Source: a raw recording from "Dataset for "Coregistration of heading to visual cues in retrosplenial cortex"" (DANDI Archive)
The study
The authors image calcium activity in posterior dysgranular retrosplenial cortex of awake, head-fixed mice inside a round, air-floated chamber with visual cues on its wall, and ask how this cortex aligns the sense of heading with visual landmarks. Recordings cover local excitatory neurons or incoming axons, with heading changed by a motor or by the mouse.

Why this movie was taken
It is one of many recordings in the collection, not chosen for what it shows. A motor turns wall and floor around female mouse SKKS089; the star-and-bar pattern repeats every 180 degrees. Excitatory neurons express GCaMP6s (Slc17a7-Cre; brighter when calcium rises). Single two-photon fluorescence panel, 1.36 µm per pixel, about 650 µm across. The clip covers 0-59.6 s of the first rotation block, 150 frames 0.4 s apart (using the paper's 10 frames/s; the file states about 20). Full turns are completed at 8.3, 16.8, 25.2, 33.9, 42.1 and 50.8 s. Cue positions and light changes are not marked. Four raw frames are averaged per frame, with slight smoothing and fixed contrast. Sideways motion is corrected; focus shifts and bleaching are not. The picture may be rotated or mirrored.

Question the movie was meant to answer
Does the activity of individual neurons vary with heading relative to the chamber, and does any such variation recur across turns or with the 180-degree repeat of the wall pattern?

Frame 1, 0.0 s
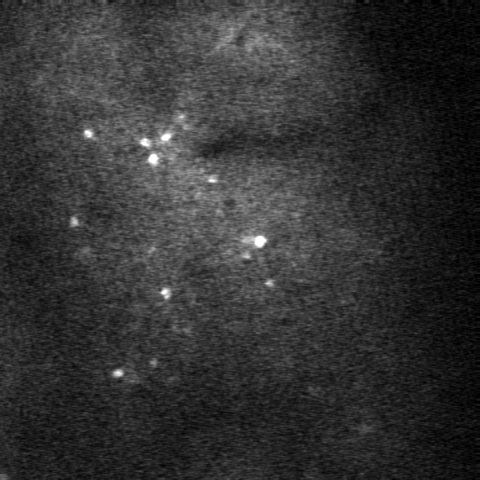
Excitatory neurons of the posterior dysgranular retrosplenial cortex sit where visual input meets head-direction and motor signals, and are thought to help anchor the sense of heading to landmarks. When such a neuron fires, calcium enters its soma through voltage-gated channels and binds GCaMP6s, which brightens within a few hundred milliseconds and fades over a second or more, so each glow is a smeared record of a spike burst. Here the motor turns the chamber around a mouse whose head stays fixed, so visual landmarks move while the vestibular organs report no turn. A neuron tied to one heading should light about once per 8.4 s turn; one driven by the local view of the repeating wall pattern should light twice.

At the start, about a dozen scattered neurons stand out, their spots roughly 10-15 µm across, as expected for somata, including a cluster of three and one very bright cell with dimmer neighbours. Most of the excitatory population stays near the dim neuropil, probably because resting GCaMP6s is faint. The bright cells may be firing, or may simply hold more indicator or be chronically calcium-loaded; only their changes over time can separate these. The dark streak is probably a blood vessel's shadow.

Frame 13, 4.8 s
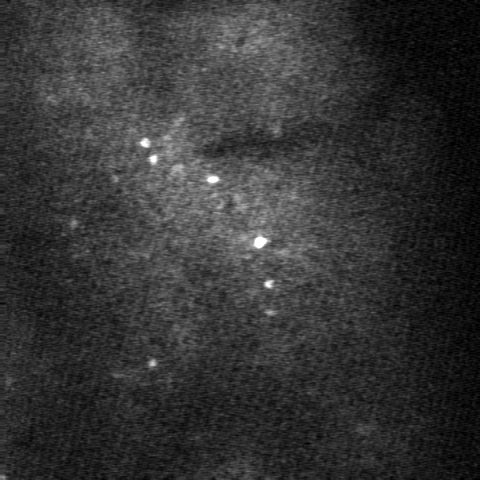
Different excitatory neurons are now taking turns being active, so much of the opening brightness was calcium from recent firing rather than excess indicator. Four somata bright at the start (the rightmost of the three-cell cluster, the cell farther out beside it, and two deeper in the lower half) fade to near background over about 1.5-4 s, as expected when spiking stops, calcium is pumped out and GCaMP6s releases it. Meanwhile one cluster neighbour brightens within 0.8 s, the cell below the vessel shadow rises to near display maximum by 4 s, another fades then relights at about 3 s, and a small isolated deep cell brightens by 4.8 s. The fine texture of the surrounding neuropil stays nearly the same throughout, so a large focus shift is an unlikely cause.

The very bright neuron never dims, so it is tonically active, calcium-loaded or clipped by the display.

Just over half a turn has passed, and the four faded cells have not relit. That gives no sign yet of a 180-degree repeat, but their opening glow may reflect firing before or at motion onset.

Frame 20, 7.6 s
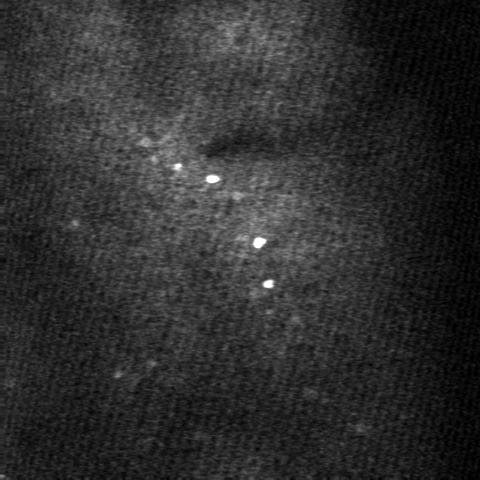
The active set of excitatory neurons changes again as the first turn nears its end. Beside the cluster, a soma that glowed weakly from 3.2 s and had dimmed by 5.6 s is bright by 6.0-6.4 s and then declines, the fast rise and slower fall expected of a spike burst read through GCaMP6s. It lies about 40 µm from the cluster member that faded earlier, so it is a different cell; that member relights weakly at its own site at 6.0-6.4 s, and one of the faded deep cells relights to a peak near 6.8 s. The other two cluster neurons are nearly dark by 7.6 s, while the cell beyond the very bright neuron dims by 5.6 s, then relights and stays bright.

Stripe interference at 6.4-6.8 s lowers confidence in faint spots there, but these brighter changes outlast it. The neuropil texture still resembles that at the start, which favours independent firing over a focus shift.

With no full turn completed, heading cannot be separated from chance. If tuned to heading, the new cell should relight near 14.8 s; if driven by the repeating pattern, near 10.6 s too.

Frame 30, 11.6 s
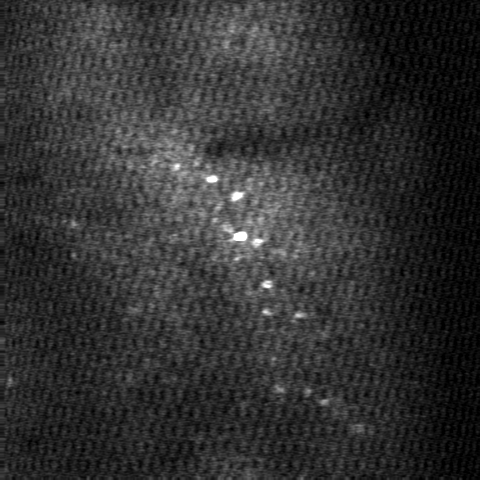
The active set turns over as the second turn begins, partly through firing and partly, it now seems, because the sampled plane has begun to drift. Two neighbouring somata about 25 µm apart trade places: one barely above neuropil at 7.6 s climbs within about 2 s and stays bright, while the other dims steadily. A soma farther below the vessel shadow brightens from about 9.6 s, and two deeper ones by 10.4-10.8 s. Separate drive to each cell would stagger the onsets like this, but so would a slow focus drift that brings cells in one by one, and the neuropil texture is gradually departing from its opening pattern. Stripe interference from 10.8 s makes the faintest spots unreliable.

The neurons brightest at 7.6 s all dim at some point here, including the very bright one, so they are probably modulated or drifting out of focus rather than permanently calcium-loaded.

The frame at 11.6 s lies about 3.3 s into turn two, and the cell just below the shadow, after dimming for about a second, is bright again. It was also bright from this phase of turn one, a first hint of recurrence, testable near 20 s, but it stayed bright for most of the time between. The cell beside the cluster shows no clear peak near 10.6 s, so a 180-degree repeat is not supported for it.

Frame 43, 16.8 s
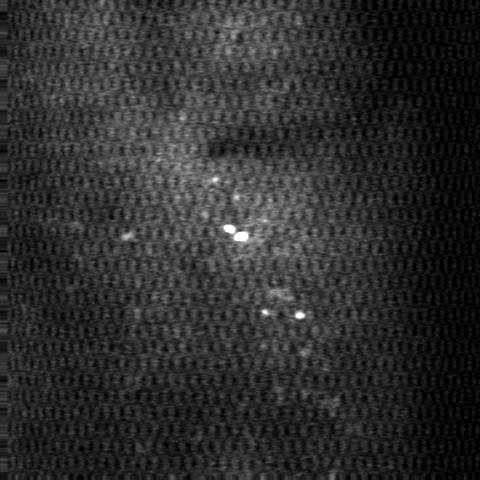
The active set changes cell by cell through the second turn while the sampled plane keeps drifting, so timed firing and slow entry into focus cannot be separated here. The neuropil texture moves steadily further from its opening pattern. In the tight pair, the neuron on the cluster side is faint at 11.6 s, brightens gradually and is near display maximum by 15.2-16.8 s, while its partner stays saturated. A deeper soma fades by about 14.4 s as a dimmer, broader signal appears beside it, and an isolated neuron far from the main band emerges around 14.4-15.2 s. The deepest row fades.

The rising pair member is not the very bright cell that dimmed after 7.6 s: it lies about 45 µm from it, and both are visible with the saturated partner at 13.6 s. The cell beside the first cluster, which should have relit near 14.8 s if tuned to heading, instead fades to neuropil by 15.2 s. It therefore fails its once-per-turn test, unless the drift has hidden it.

The two neurons below the vessel shadow collapse together between 16.0 and 16.8 s, fast for GCaMP6s decay; returning interference and a larger sideways correction suggest tissue movement contributes, although the pair and a deeper cell stay bright.

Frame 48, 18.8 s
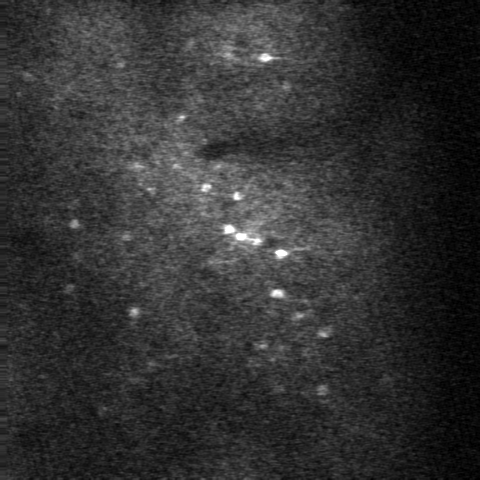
As the third turn begins, many excitatory neurons brighten almost together, either from shared drive such as an arousal-linked burst or because the imaged plane has moved. From 18.0 to 18.8 s, somata emerge beside the tight pair, deeper down, to the far side and above the vessel shadow. Meanwhile the pair shrinks from saturation and a deeper bright cell fades.

A focus shift is the stronger suspect. Just below the vessel shadow, one soma is lost while another appears about 14 µm away, a hazy deeper signal sharpens into a compact soma, and the shadow changes shape. Real firing may add to this, as the cell between shadow and pair climbs within about 0.8 s.

The very bright cell of the opening is back beside the pair, forming a row of three, but the bright cell beyond them was dark at the start and the original cluster is missing. The neuropil texture is by now very unlike that of the first seconds. The tissue on view is therefore probably a different depth, and recurrence across turns one to three cannot be judged from which cells appear.

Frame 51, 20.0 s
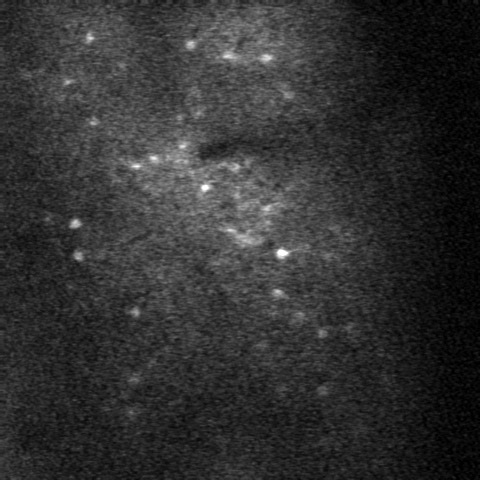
The plane of cortex being sampled has probably moved again, so most of this turnover among excitatory neurons should not be read as firing. The row of three somata and the neuron between them and the vessel shadow are still compact at 19.2 s, but by 19.6 s they have collapsed to faint, elongated haze, probably neuropil or out-of-focus cell edges. Losing four bright neurons within 0.4 s is too abrupt for calcium clearance and GCaMP6s unbinding. In the same step, other somata emerge beside the tip of the shadow and far above it, with more by 20.0 s. Shared network drive could add to this but would not explain the collapse.

The neuron beyond the row stays near display maximum, so the shift must be small or that cell deep enough to span it. The soma now below the shadow brightens by 19.2 s and weakens slightly by 20.0 s, roughly the turn phase I wanted to test. It lies about 14 µm from the cell that was bright there in turns one and two and is probably a neighbour. The original cell is lost, so this neither supports nor refutes heading tuning.

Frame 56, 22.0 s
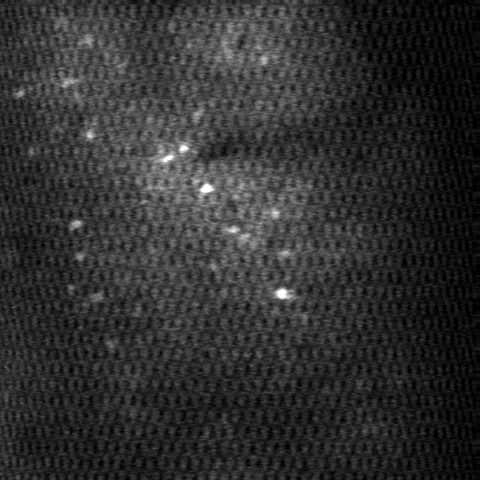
Some excitatory neurons now change smoothly enough to suggest real firing, although the sampled plane still wavers. The neuron beyond the row, near display maximum at 20.0 s, fades stepwise over about 1.5 s, the pace expected when spiking stops and GCaMP6s releases calcium. A neighbour about 55 µm deeper in the field, also bright near 19 s, brightens again from about 21.2 s and is near maximum by 22.0 s, possibly as it fires a second time. A slow focus drift could mimic this exchange.

Other changes look like moving tissue. Two somata of the row return from haze to compact spots by 20.4 s, supporting the earlier focus shift, then weaken abruptly between 21.6 and 22.0 s, just as the soma below the vessel shadow and two at its tip brighten. The four neurons far above the shadow are mostly lost by 20.8 s.

The half-turn point passed near 21 s. The deep neighbour's two peaks are only about 140° apart and fall within the unstable stretch, and no other traceable neuron repeats an earlier peak, so neither heading tuning nor a 180-degree repeat gains support.

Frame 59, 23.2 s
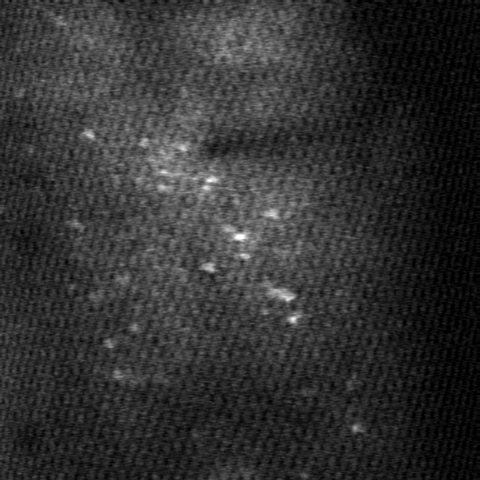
The sampled plane is probably still moving through the tissue, so the active set of excitatory neurons appears to slide along the band more than it truly switches. At the vessel shadow's tip, two compact somata thin out by 22.4 s and are lost in haze with fine curved strands by 22.8 s, probably processes. The soma below the shadow shrinks, leaving two small spots by 23.2 s. One is at its own place; the other is about 14 µm away, where a different soma was bright in turns one and two. Other somata emerge deeper in the field.

The bright deep neuron gives way to a neighbour about 13 µm away, so its rise, which I read as possible firing, may also be focus drift. The soma on the far side of the band is near display maximum only at 22.4 s, and half its glow is gone by 22.8 s, brisk for GCaMP6s.

One soma of the row brightens by 22.8 s, about 6 s into the turn. That is near the phase of the turn-one event beside the first cluster, but the two sites are about 130 µm apart, so this is not the same cell and offers no hint of recurrence.

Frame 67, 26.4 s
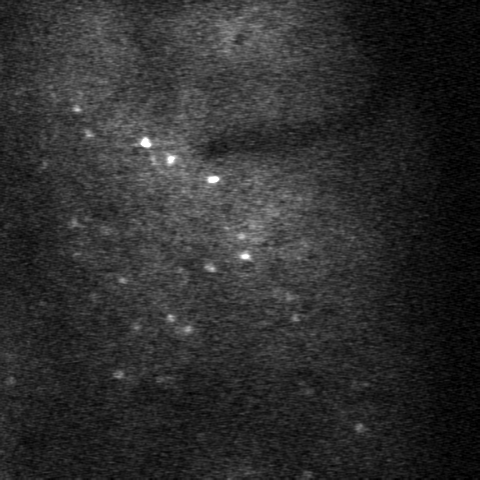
The sampled plane swings back toward its opening level and seems to settle, so sustained calcium signals in individual excitatory neurons can be read more confidently. The neuropil texture again resembles that of the first turn. The first changes are still suspect: within 0.4 s the soma below the vessel shadow, at the site lit in turns one and two, and the lower member of a pair about 27 µm apart brighten, while another soma sharpens out of haze beside the shadow, and a fourth, once part of the opening cluster, is near display maximum by 24.4 s. A deep soma bright at the start also returns, peaking near 24.4 s. Focus recovery could explain much of this, though spiking may add to it.

After that most somata hold position and shape. The pair's upper neuron and two deeper ones fade gradually, as calcium clearance and GCaMP6s unbinding would produce, while two deeper somata emerge slowly, probably as they begin firing.

The three brightest somata near the shadow stay lit across the turn boundary at 25.2 s, for at least 2 s or some 85° of rotation. Broad tuning, repeated bursts or slow indicator decay could each do this. The soma below the shadow was also bright late in turn two but was lost near that turn's end, so its recurrence is weak and neither periodicity is established.

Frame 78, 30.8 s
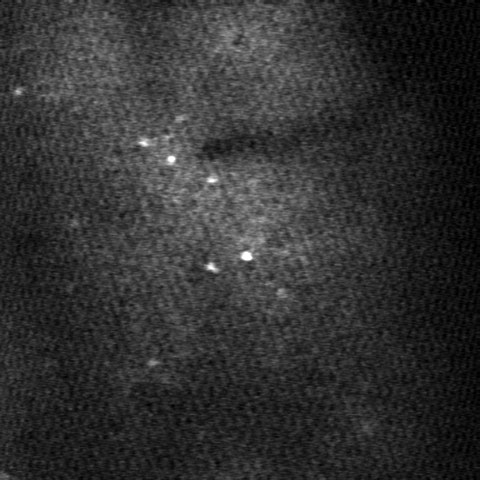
Several excitatory neurons now hold their calcium signals long enough to look like sustained or repeated firing in a fairly steady plane, until the last second. A soma in the deeper pair, dim at 26.4 s, is bright by 27.2 s and stays so, while its neighbour about 50 µm away remains bright. The fixed positions make new spiking likely. The soma below the vessel shadow instead fades gradually over about 3 s, probably as firing declines and calcium is cleared.

The neuron farthest from the shadow tip stays near display maximum until 30.0 s. With the previous interval, that is about 230° of rotation, which argues against narrow heading tuning unless its indicator is saturated. By 30.8 s it has become a thin remnant as a faint soma appears nearby, so focus movement may again contribute. The fainter deep somata are mostly lost by then, but stripe interference from 28.0 s obscures when.

The half-turn point passed near 29.5 s without a clear second peak in the traceable neurons, giving no support for a 180-degree repeat.

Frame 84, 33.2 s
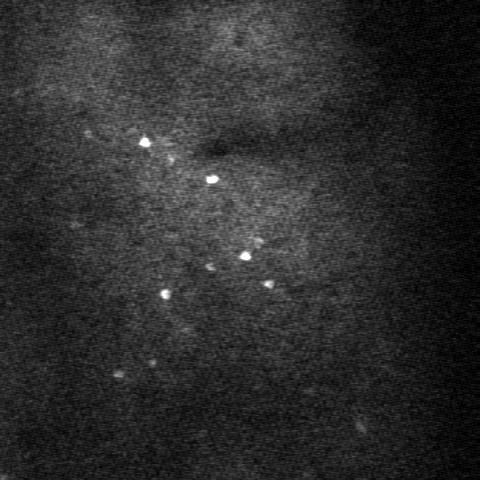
Three excitatory neurons light up almost together late in turn four, from either shared drive or a sampled plane swinging back into place. The soma below the vessel shadow, the one farthest from its tip and a deeper cell last bright at the start of the clip are dim or absent at 32.4 s, bright by 32.8 s and still bright at 33.2 s. Spike bursts could raise GCaMP6s that fast. However, faint somata near the shadow tip fade as these return, one deep-pair neuron had lost most of its glow within 0.4 s by 31.2 s, and an isolated soma about 95 µm deeper does the opposite, bright at 31.2-32.4 s and fading by 33.2 s. Focus therefore probably contributes. The neuron beside the tip instead fades over about 1 s, consistent with calcium clearance.

The other deep-pair neuron stays near display maximum, now for more than 9 s since it lit at 23.6 s, or over a full turn, so it is broadly active or clipped.

The soma below the shadow brightens about 7.6 s into this turn, close to its rise late in turn three. In between it declined slowly, still moderately bright at the midpoint and lowest near 31-32 s. This favours once per turn over twice, but only tentatively.

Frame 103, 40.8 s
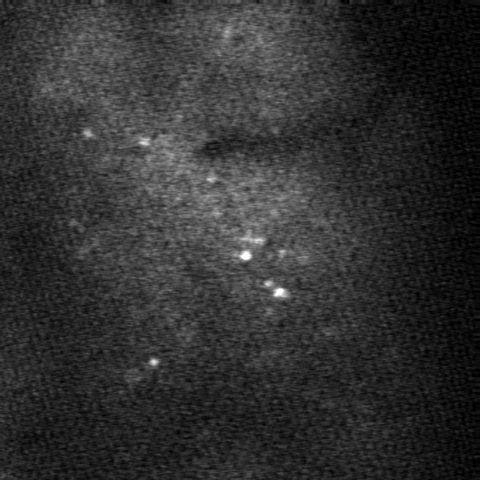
Neuronal firing and movement of the sampled plane are again mixed, and two groups of excitatory neurons seesaw. At 36.8 s the neuron farthest from the shadow's tip is lost, another appears nearer the tip, and two deeper somata brighten, one of them the isolated soma last bright near 32 s. By 38.4 s this reverses, and by 40.8 s the same deeper two are bright again as that neuron dims. The 4 s spacing is close to half a turn, but the fine neuropil texture changes in step with the seesaw, so a wobble of brain or optics, perhaps linked to rotation, is the likelier cause than a 180-degree response.

Some changes fit calcium dynamics better: the deeper soma that lit at 32.8 s fades over 1-2 s from 33.2 s, while a neighbour of the persistent deep-pair neuron brightens gradually until 35.6 s. That persistent neuron has been bright for about 17 s, two full turns, so it shows no visible heading tuning, unless clipping hides it.

The soma below the shadow dims by 35.6 s, is bright at 36.8-38.4 s and faint by 40.8 s. This mid-turn return undercuts my earlier lean toward once per turn.

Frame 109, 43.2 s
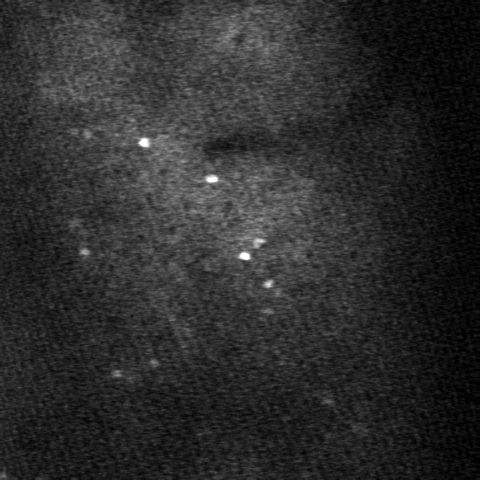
One excitatory neuron probably fires a new burst as turn five ends, while others flicker as the sampled plane wobbles. The soma farthest from the vessel shadow's tip is bright at 41.6 s, faint at 41.2 and 42.0 s, then bright from 42.4 s; each time it fades, a soma nearer the tip shows through. GCaMP6s cannot clear and refill that fast, so tissue movement is the likelier cause.

The soma below the shadow jumps from faint to bright by 41.2 s and stays bright through those swings, which favours a real calcium rise. This comes about 7.3 s into the turn, close to its rises late in turns three and four, so a once-per-turn component regains some support. Its mid-turn brightening near 37 s leaves a half-turn repeat possible, and rotation-linked motion is not excluded.

The lower bright deep neuron and the isolated deep soma that seesawed with it fade unevenly, probably a mix of calcium clearance and focus. A deep neighbour about 50 µm from that isolated soma, bright at the start and near the ends of turns three and four, lights weakly at 42.4-42.8 s, again close to a turn boundary. The persistent neuron stays near display maximum.

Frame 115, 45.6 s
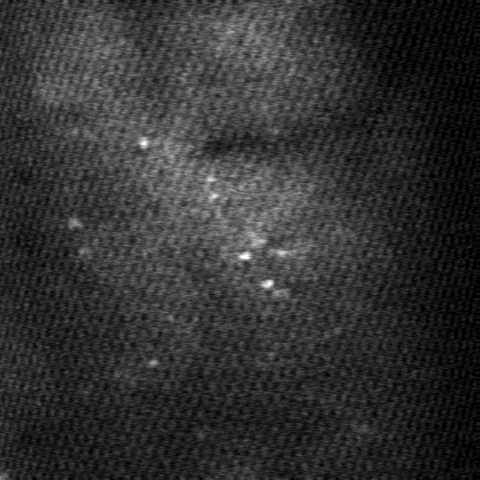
The excitatory neuron below the vessel shadow probably stops firing early in turn six. Its soma fades from near display maximum at 43.2 s to a faint spot by 44.8 s, a pace that suits calcium clearance and GCaMP6s unbinding. It also faded after the starts of turns four and five, so the late-turn rise and early-turn fall now form a more consistent once-per-turn pattern. Its mid-turn brightening in turn five began near 2.9 s; at that phase here it is lost, then only faint at 45.6 s, so no second peak has yet recurred.

The sampled plane is still moving, however. At 45.2 s the neuron farthest from the shadow tip, the persistent neuron and the lower deep one are all weak, and by 45.6 s all three have partly or fully recovered, too fast for independent clearance and refilling. Stripe interference worsens this dip. The persistent neuron's dimming shows it is not always clipped, but not that it is tuned.

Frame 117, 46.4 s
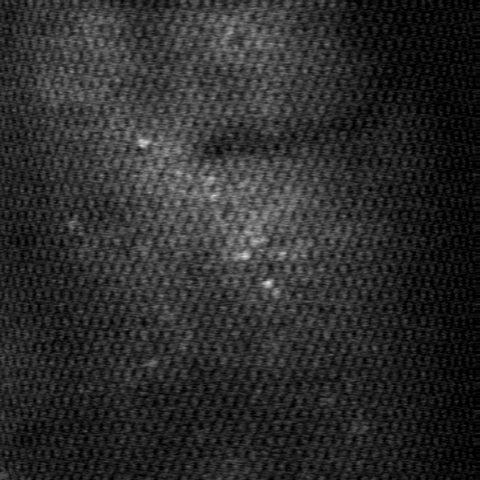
The excitatory neurons show no clear new burst as turn six passes its halfway point, near 46.3 s. The two small spots just below the vessel shadow, one of which is the soma I have been following, only weaken from 45.6 s. In turn five that soma was bright from about 2.9 to 4.5 s into the turn. It now stays faint through nearly all of that window, so its earlier mid-turn brightening looks less like a response to the 180-degree wall repeat. The next test of its once-per-turn pattern is a rise near 49.5 s.

The neuron farthest from the shadow's tip and the persistent neuron are still bright at 46.0 s but clearly dimmer by 46.4 s, and the isolated deep soma fades to a smear. Several cells losing signal together as stripe interference strengthens suggests degraded imaging or a small focus shift more than shared silencing, though falling calcium may contribute. Their partial recovery at 45.6 s was therefore brief and says nothing about tuning.

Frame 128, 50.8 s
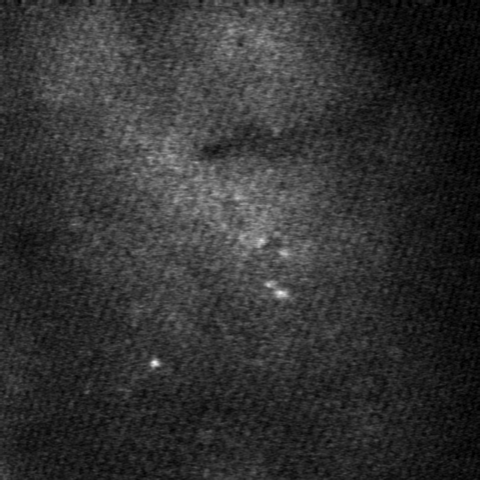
The isolated deep excitatory neuron probably brightens as turn six ends, while the neuron I was following fails its test. The isolated soma is lost at 48.0 s, faint at 48.8 s, bright by 49.2 s and near display maximum at 50.8 s. It was also bright late in turn four (31-32 s) and near 41 s in turn five, but equally near 37 s, about half a turn before that, when it rose and fell with the shifting neuropil texture. Its repeats may therefore be focus as much as firing.

The soma below the shadow is already nearly lost at 47.2 s, when the small distinct spot still there is a neighbour about 25 µm deeper in the field. It does not rise near 49.5 s and stays near neuropil through 50.8 s. The interference weakens by then, so it cannot hide a strong response. Either the neuron did not fire or it left focus, so my once-per-turn pattern for it is weaker.

Focus movement remains likely: most bright somata dim together at 48.0 s. The persistent neuron does not clearly recover, and the one farthest from the shadow tip partly recovers, then disappears by 50.8 s. Meanwhile the lower deep neuron dims after 50.0 s as its neighbour about 19 µm away brightens, an exchange that firing or a small shift could produce.

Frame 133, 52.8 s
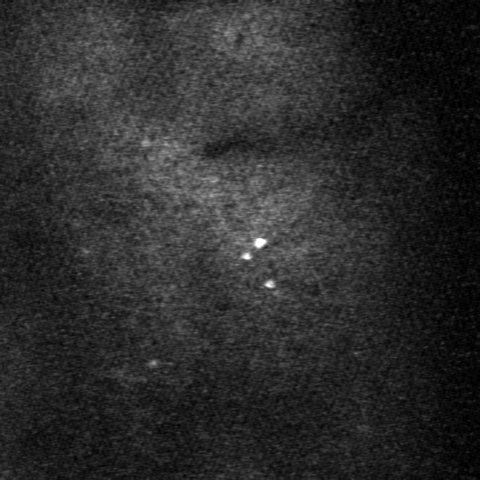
One excitatory neuron probably fires a strong burst early in turn seven. The upper soma of a pair about 26 µm apart, at the site of the very bright cell of turn one, is faint at 50.8 s, slightly brighter by 51.6 s, and at display maximum from 52.0 s onward; its partner, at the persistent neuron's site, emerges beside it at about the same time. GCaMP6s can rise that quickly during a dense burst, and the weakening interference cannot explain so large a gain. However, a nearby soma disappears by 52.0 s, while in the close pair just deeper, one neuron sharpens as the other fades by 52.4 s. A small focus shift therefore probably contributes.

The isolated deep neuron stays bright until 52.0 s, then becomes faint by 52.8 s, probably as firing ends and calcium is cleared, although focus may hasten the drop. It also faded around the start of turn five and, unevenly, during early turn six, but in turn five it relit within about 1.5 s and peaked again near mid-turn. Its once-per-turn hint is therefore not strengthened, and tissue movement could produce the same pattern.

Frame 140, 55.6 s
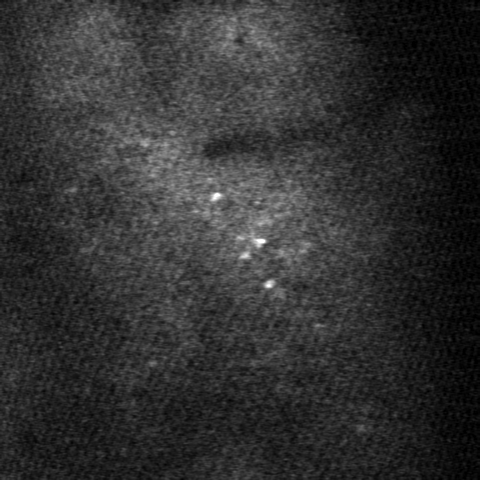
An excitatory neuron about 65 µm below the vessel shadow probably fires midway through turn seven. Its soma is indistinguishable from neuropil at 53.6 s, compact and bright by 54.4 s, and still bright at 55.6 s. The close pair keeps its place across that onset, so a calcium rise is more likely than a large focus shift. It lies about 25 µm deeper in the field than the soma I followed below the shadow, at the site of the small spot seen at 47.2 s, so it is a different cell. Its onset 2.8-3.6 s into the turn therefore says nothing about the followed neuron, which stays dark throughout.

The pair's upper neuron shrinks from display maximum after 53.6 s while its partner dims, at a pace that suits a burst ending and calcium being cleared. Faint spots and strands beside them by 55.6 s suggest that focus contributes. The isolated deep neuron stays faint, so it shows no half-turn peak.

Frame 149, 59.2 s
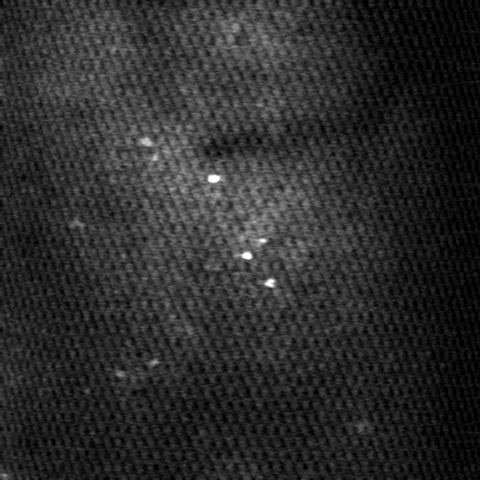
Two pairs of excitatory neurons change places late in turn seven, so new firing and a shift of the sampled plane are hard to separate. The soma about 65 µm below the vessel shadow fades by 56.8 s, a pace that suits calcium clearance. One about 25 µm nearer the shadow is then faint, grows through 58.0 s and stays at display maximum from 58.4 s. Meanwhile, in the pair deeper down, the lower neuron brightens by 57.6 s as the upper one fades. The gradual climb suits a spike burst, but simultaneous exchanges implicate focus.

Both shadow-side somata are visible at 56.8 s, so they are separate cells. The nearer one sits at the site of the neuron I followed, so its late-turn rise, about 6.5-7.5 s into the turn, has returned after missing turn six.

The isolated deep soma brightens near 56.8 s but is fading by 58.4 s, earlier in the turn than before, while its deep neighbour, lit near several earlier turn boundaries, reappears faintly from about 58.4 s. Once-per-turn activity remains a hint, and no 180-degree repeat is established.

